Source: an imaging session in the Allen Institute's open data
# The cells that prefer a blank screen: layer 2/3 of visual cortex in a mouse that sat, then ran

A high-contrast moving pattern is supposed to excite the visual cortex. While this mouse sat still, it did so only modestly. Compared with the grey gaps between them, drifting stripes raised the summed activity of 817 excitatory neurons by 15% on average, and at two of four recording sites they lowered it. Beneath that small total, one set of cells was switching on while another, busy whenever the screen was blank, was switching off.

The mouse then supplied an experiment of her own. After sitting through 33 minutes of stripes, she ran for the remaining 24 minutes of the session. The same cells can therefore be compared across two long, nearly unbroken states. Between them, the balance of excited and suppressed cells shifted, and some neurons lost most of their response while their neighbours gained.

## The circuit and the experiment

Layer 2/3 of the primary visual cortex (V1) receives input from layer 4 and sends its output to higher visual areas. Local inhibitory neurons restrain its excitatory cells, and signals about arousal and movement adjust that restraint. Here the excitatory cells, marked by the gene Cux2, carried the calcium indicator GCaMP6f. A two-photon microscope followed them about 11 times a second at four sites, each at roughly 150 and 250 µm deep. "Activity" below means the size and frequency of calcium events, an indirect measure of firing. Inhibitory cells were not recorded.

The mouse, a 131-day-old female, was head-fixed on a running disc and had no task. For ten minutes, small patches mapped each cell's receptive field, the part of the screen it responds to. Then came 1,500 drifting gratings, presumably filling the screen, each lasting one second and followed by 1.25 seconds of grey. They were of 100 kinds, combining four orientations, five stripe widths and five drift rates. A minute without stimuli, taken to be steady grey, ended the session.

The standard properties were present. Responses reached half their peak 0.11 to 0.14 seconds after a grating appeared. Some 83% of cells distinguished among gratings, and 30% had a detectable receptive field. Among 428 cells strongly tuned in at least one state, the typical one responded at more than half strength to only three of the 100 gratings. Nearly half preferred the slowest drift, 1 Hz, and a quarter preferred the finest stripes, nominally 0.32 cycles per degree.

## Nearly one cell in five is switched off by gratings

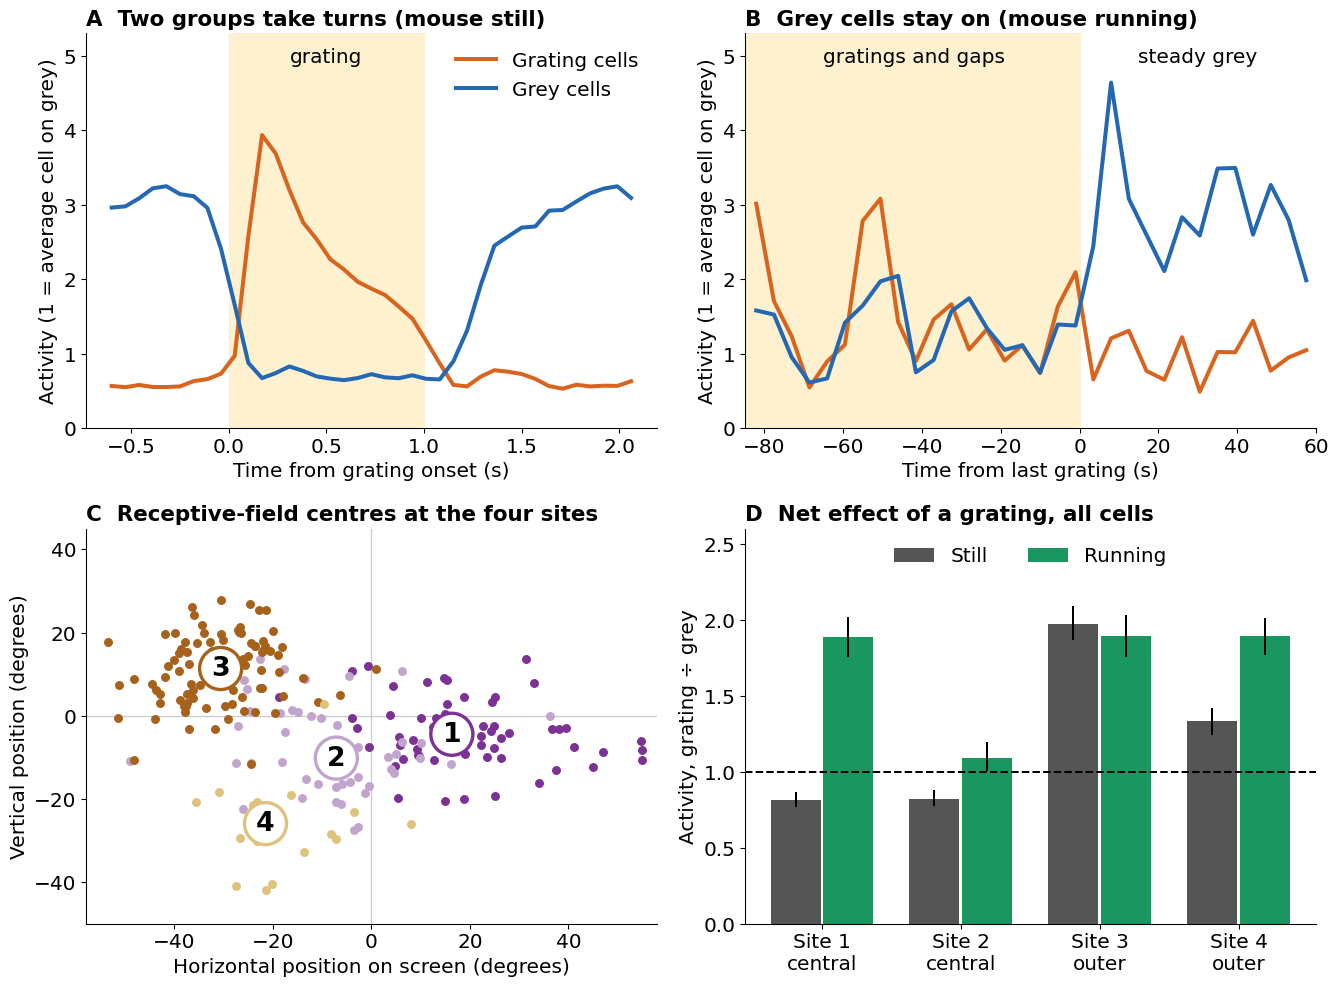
In the still mouse, 257 cells (31%) were reliably more active during gratings than during the grey gaps, and 150 (18%) were reliably less active. Chance would give about five and two. I will call them grating cells and grey cells, although they are the two ends of a continuum. On trials not used to pick them, grating cells rose almost fourfold and grey cells fell to a quarter of their activity on grey (panel A; measurement blur makes the fall seem to start early).

Grey cells supplied 42% of all activity in the gaps and only 10% during gratings. As a group they were suppressed by every one of the 100 gratings. Coarse, fast stripes worked best, removing 80 to 86% of their activity, whereas the finest stripes removed 50 to 60%. About a fifth of them nevertheless had a favourite grating that at least doubled their activity.

Their activity on grey was more than a rebound from the preceding stimulus. Through the final blank minute, with the mouse running, they stayed about three times as active as grating cells (panel B). Nor was the suppression borrowed from the glow of surrounding axons and dendrites. Uncorrected fluorescence fell in 86% of these cells, while the tissue around them typically did not change.

The population's net 15% rise is less firm than this division. Counting small calcium fluctuations as well as distinct events makes it about 55%. Measured against ten seconds of steady grey just before the gratings began, it becomes a fall of 23%.

Other work suggests a mechanism for the suppression. In mouse V1, high-contrast gratings excite somatostatin interneurons, which inhibit excitatory cells. They also suppress VIP interneurons, which normally hold the somatostatin cells back (Millman et al., 2020, eLife). That study found many layer 2/3 excitatory cells that prefer low contrast, although outright suppression was rare among them at the one stripe width and drift rate it used. My guess is that grey cells are such neurons: close to threshold when inhibition is weak, and overwhelmed when a pattern recruits it.

## Suppression dominates at two sites that view the middle of the screen

Two sites had receptive fields centred roughly 10° and 20° from the middle of the screen, and two lay about 33° out (panel C). At the central sites, grey cells outnumbered grating cells, 28% to 16%. At the outer sites the proportions were 7% and 49%. In the still mouse, gratings lowered total activity by 18% at each central site, but raised it by 97% and 33% at the outer ones (panel D). This ordering held at both depths, throughout the still period and however activity was measured. Drift rate mattered too: at the central sites, 1 Hz gratings raised activity slightly and 15 Hz gratings halved it.

Size also seemed to matter there. During mapping, a small patch on their receptive fields raised activity by 44% and 11% compared with distant patches. Large gratings of the same stripe width and drift rate later lowered it by 35% and 44%. More stimulus gave less response, which is the signature of surround suppression: inhibition driven from beyond a cell's own receptive field. Grey cells as a group, however, were not excited even by the small patch.

Running removed the net suppression. The ratio of grating activity to grey activity climbed from 0.82 to 1.88 at one central site, partly because activity in the gaps fell by a third, and from 0.82 to 1.09 at the other. One outer site also climbed, from 1.33 to 1.90, while the other hardly changed, going from 1.97 to 1.89. Grey cells now kept 40% of their activity, and only about a third of them remained reliably suppressed.

Locomotion is known to weaken surround suppression in mouse V1 (Ayaz et al., 2013, Current Biology), which could contribute to this shift. The difference between sites could follow if central cells are enclosed by stripes on all sides, while part of an outer cell's surround falls beyond the stimulus. That part is a guess. Within a site, cells looking further out were no less suppressed, and four sites cannot separate screen position from real regional differences in V1.

## Running strengthens most responses and weakens a minority

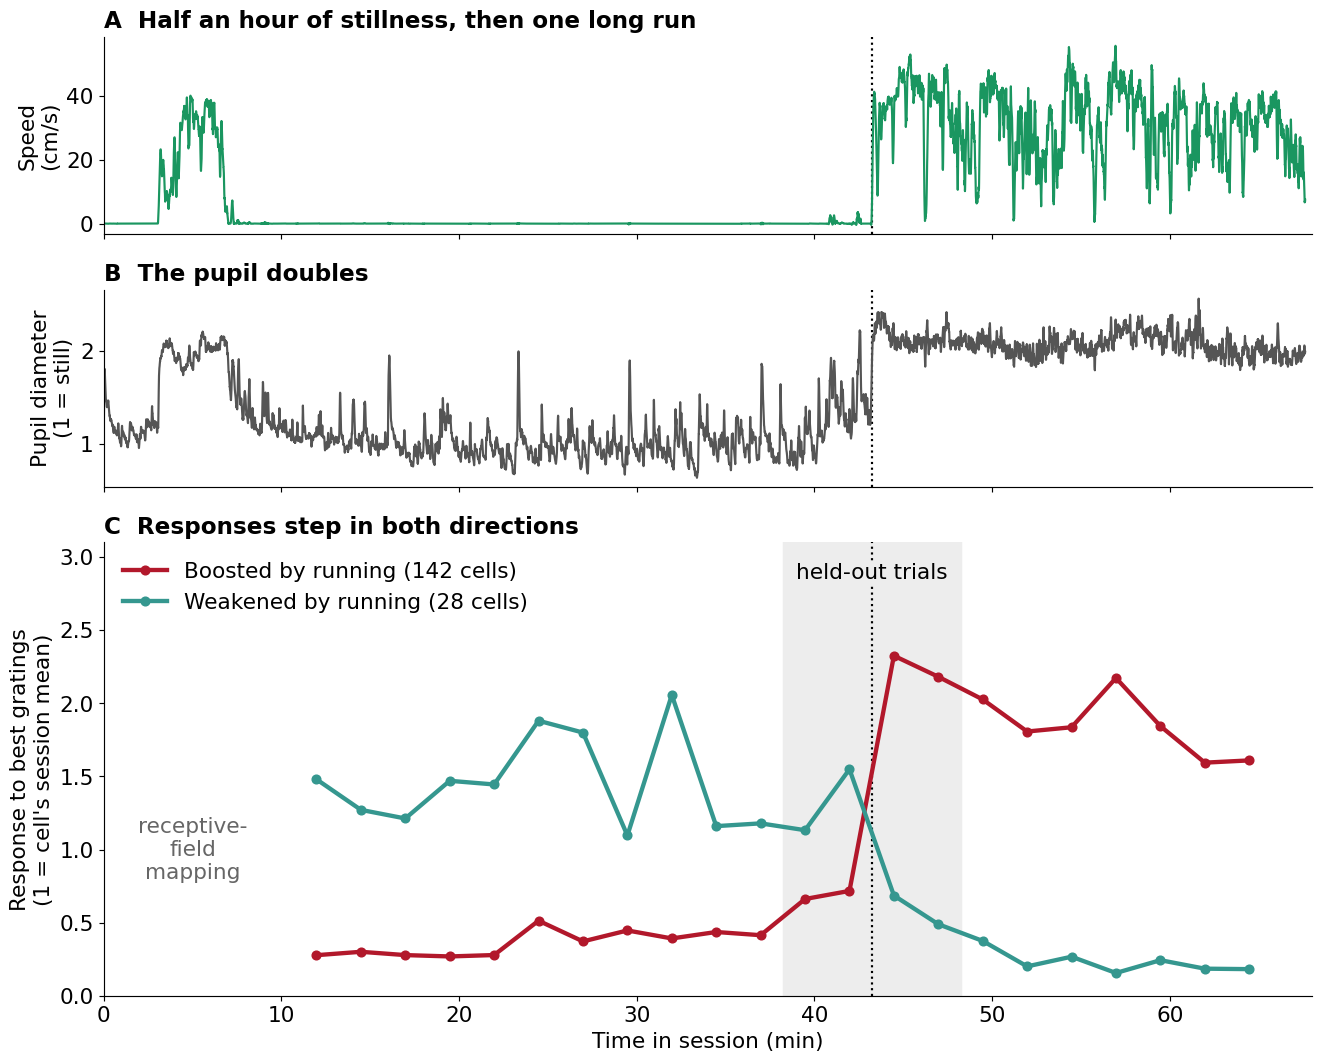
When the long run began, the pupil doubled in diameter and speed settled around 35 cm/s. The median strongly tuned cell responded 1.7 times as much to its best gratings, or 1.4 times among cells strongly tuned in both states. Activity in the grey gaps stayed the same overall, falling at the central sites and rising at the outer ones. Deeper cells gained more than shallow ones, 2.0-fold against 1.5-fold, an order seen at three of the four sites.

The median conceals opposite fates. Responses at least doubled in 43% of the strongly tuned cells and at least halved in 15%. The change was statistically reliable for 161 boosted and 32 weakened cells, and weakened cells turned up at every site and depth.

Because the run came late, slow drift of the focal plane is a serious rival, and the focus did move by 7 to 15 µm over the session. But the change was largely a step. Panel C follows cells chosen without using the five minutes on either side of the transition. Across those ten minutes the boosted cells tripled their response and the weakened cells lost more than half. Most of the change was in place within a minute of running, although it began in the restless minutes beforehand and the weakened cells went on declining. A four-minute run early in the session had also pushed the cells the same ways: those later boosted were 21% more active than at rest, and those later weakened were 32% less active.

Cells mostly kept their preferences. Of those tuned in both states, 73% kept the same best orientation. The population also became more informative. Its response on a single trial identified the grating, out of 100, on 58% of still trials and 74% of running trials. Yet the code was not simply the same pattern made louder. A readout fitted to the late still period scored 51% on earlier still trials and only 39% on running trials.

The state outlasted brief slowdowns. When the mouse dropped below 10 cm/s, her pupil stayed wide and responses remained 1.5 times their still level. This suggests a sustained arousal signal, although a doubled pupil also admits four times as much light, so part of the change could begin in the retina. Acetylcholine is a candidate signal, because cholinergic axons in cortex stay active through the long pupil dilations of locomotion (Reimer et al., 2016, Nature Communications). The weakened cells may be those that gain more inhibition, recruited by their boosted neighbours, than they gain in drive.

## Responses recover between gratings but fade over the long run

Within one preferred grating, activity peaked at about 0.2 seconds and sank to half by the end, in both states. The short gap was enough to restore it. After a grating of the same orientation and similar stripe width, responses were 100% of normal in the still mouse (95% interval, 89 to 112%) and 112% in the running mouse. Any fatigue specific to the previous stimulus was small.

A much slower decline appeared during the run. Responses to preferred gratings were 31% smaller in its last six minutes than in its first six, and they fell at every site and depth. The loss was still about 25% among trials matched for speed and pupil size. Across cells it was uncorrelated with changes in resting fluorescence, which argues against cells simply slipping out of focus. Meanwhile the grey cells' activity in the gaps held steady.

Repetition alone is an unlikely cause, because responses had grown by 20% over half an hour of the same gratings in the still mouse. That growth tracked cell brightness and may partly be optical. One reading is that the boost from running wears off over tens of minutes, even while the legs and pupil still signal high arousal. A single run cannot distinguish this from habituation that occurs only in the aroused state.

## At rest, grey cells wax and wane roughly every 80 seconds

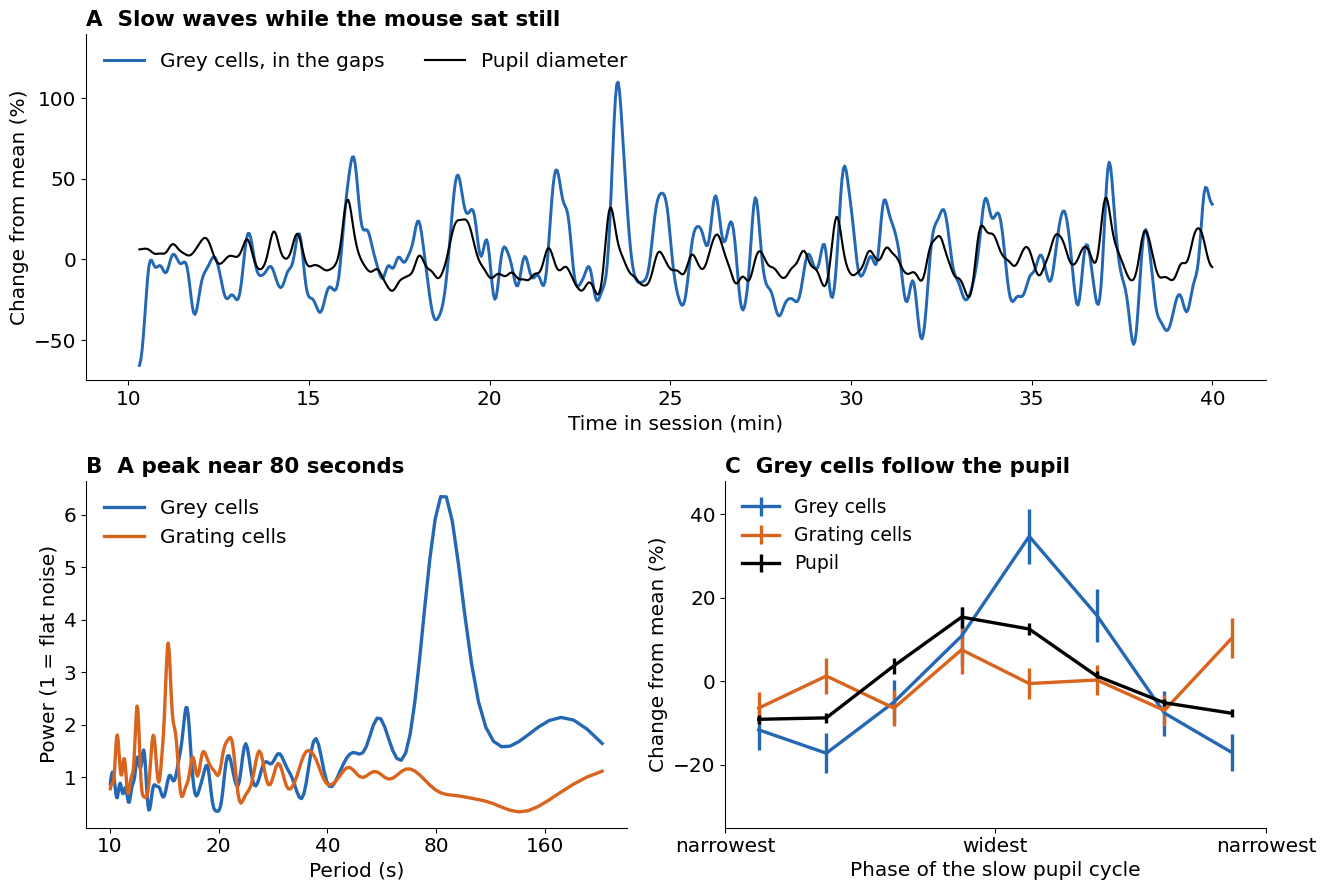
The half hour of stillness had a structure of its own. The grey cells' activity in the gaps rose and fell with a dominant period of about 82 seconds. A similar peak appeared in each half of the still period and at each central site separately. The rhythm was loose, with single cycles lasting from about 40 to 120 seconds, and some 22 cycles are too few to establish a true oscillator.

The link to the pupil was firmer. As its diameter swung about 13% either side of the mean, grey cells went from a fifth below their mean to a third above, trailing it by roughly six seconds. The two slow signals had a correlation of 0.77, whereas shifting one in time never gave more than 0.37. The 28 grey cells of the outer sites lacked the 80-second peak but still followed the pupil. The largest waves came after small fidgets on the disc, yet the correlation was as strong without them. The visual responses of grating cells moved by only a few percent over the same cycle, so the whole image was not simply brightening and dimming. (Their own small peak near 15 seconds, in panel B, is unexplained.)

These mild swings, probably of arousal, thus changed the circuit's background activity and left its driven responses almost alone. Pupil size is known to track noradrenaline and acetylcholine input to cortex (Reimer et al., 2016), and a slow cycle in those inputs could move cells that sit near threshold. A visual explanation also remains open. A wider pupil admits more light, and the eye's position tracked the grey cells as closely as the pupil did.

## Activity on a blank screen carries a faint trace of tuning

During the final grey minute, while the mouse ran, cells at the same site fluctuated together more if they liked the same gratings. Pairs with closely matched tuning had an average correlation of 0.045, against 0.023 for pairs with dissimilar tuning. The relationship was beyond chance but weak: across pairs, similarity of tuning and spontaneous coupling correlated at only 0.06. About half of that came from fluctuations shared by the whole population. The remainder would fit shared inputs or preferential connections among similarly tuned cells.

One result goes against a tempting picture of two teams that inhibit each other. In this one minute without a stimulus, grey cells and grating cells did not alternate. They were slightly positively correlated, at 0.025, close to the 0.03 among grating cells. Their opposition seems to be imposed by the stimulus.

## Gratings pace the run, but the cells' summed response does not predict it

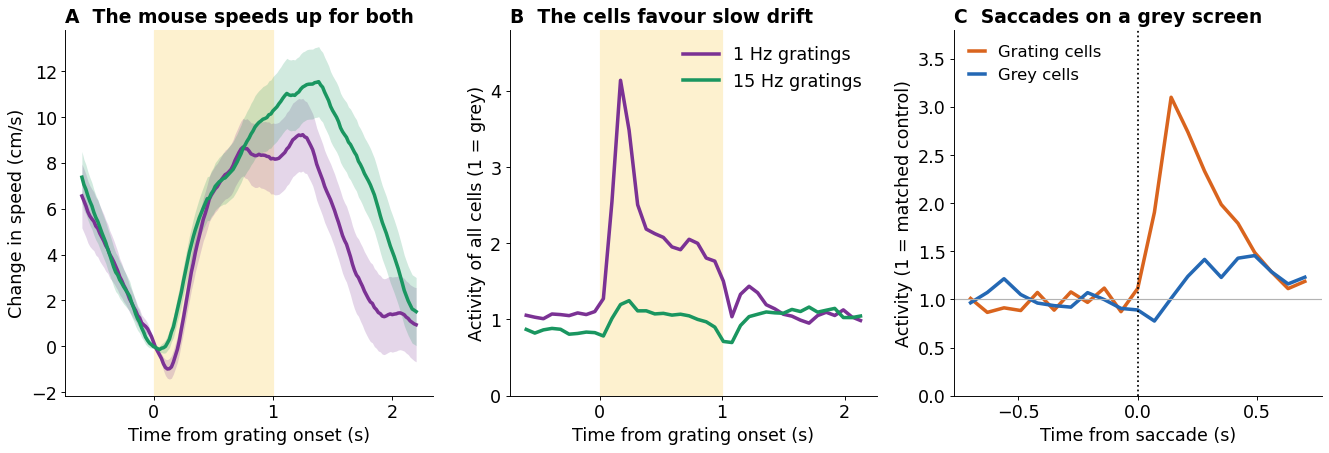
Although nothing was asked of her, the running mouse locked her pace to the screen. She began to accelerate about 0.15 seconds after a grating appeared, went from 26 to 36 cm/s on average, and slowed again in the gap. She sped up on 76% of 621 trials. The rhythm lasted throughout the gratings and vanished when they stopped. The same gratings had produced no such surges while she sat.

The summed output of layer 2/3 was a poor match to this behaviour. Gratings drifting at 1 Hz raised total activity 2.3-fold and those at 15 Hz left it almost unchanged, yet both added about 10 cm/s (panels A and B). From trial to trial, the size of the early cortical response was unrelated to the acceleration that followed (correlation 0.02). The surges did not create the visual responses either, since grating cells responded equally well on trials when she slowed.

A separate route to locomotion, perhaps through the superior colliculus, is a plausible guess, and the fixed beat of the gratings may have let her anticipate them. A cortical role is not excluded, because the flat total at 15 Hz hid a rise in grating cells and a fall in grey cells.

## Cells follow eye movements and give little warning of them

Restlessness foreshadowed the long run. In the three minutes before it, the pupil was 38% wider than earlier and the mouse made 22 saccades, or rapid gaze shifts, nearly all while shuffling on the disc. She had made only 14 in the previous half hour.

For 67 saccades made while the screen was grey, population activity in the preceding half second was close to normal, at 1.02 times its level at matched moments. In the 0.4 seconds afterwards it rose by 64%. Grating cells carried most of this burst, rising 2.4-fold, while grey cells rose only 1.2-fold (panel C). These saccades typically came as the running mouse slowed and picked up again, but the burst stood out even against moments with a similar change of pace. Saccades do not explain the boost from running, which was almost unchanged on trials without them.

V1 is known to receive a non-visual saccade signal from the pulvinar nucleus of the thalamus, beginning shortly before the eye moves (Miura and Scanziani, 2022, Nature). Imaging at this speed could miss so brief a lead. The burst here may include that signal. However, it favoured the visually driven cells and was largest at one outer site, so the edge of the screen sweeping across the retina is another possible cause.

## What this session adds

These are observations from one mouse, with one long change of state, and the inhibitory mechanisms are inferred from other work. Within those limits, a blank screen did not leave layer 2/3 idle. It left a particular minority of cells active, and their activity rose and fell with slow changes of the pupil. A large pattern handed activity from those cells to others. Whether the total went up or down depended on the site, on the grating and on whether the animal was running.

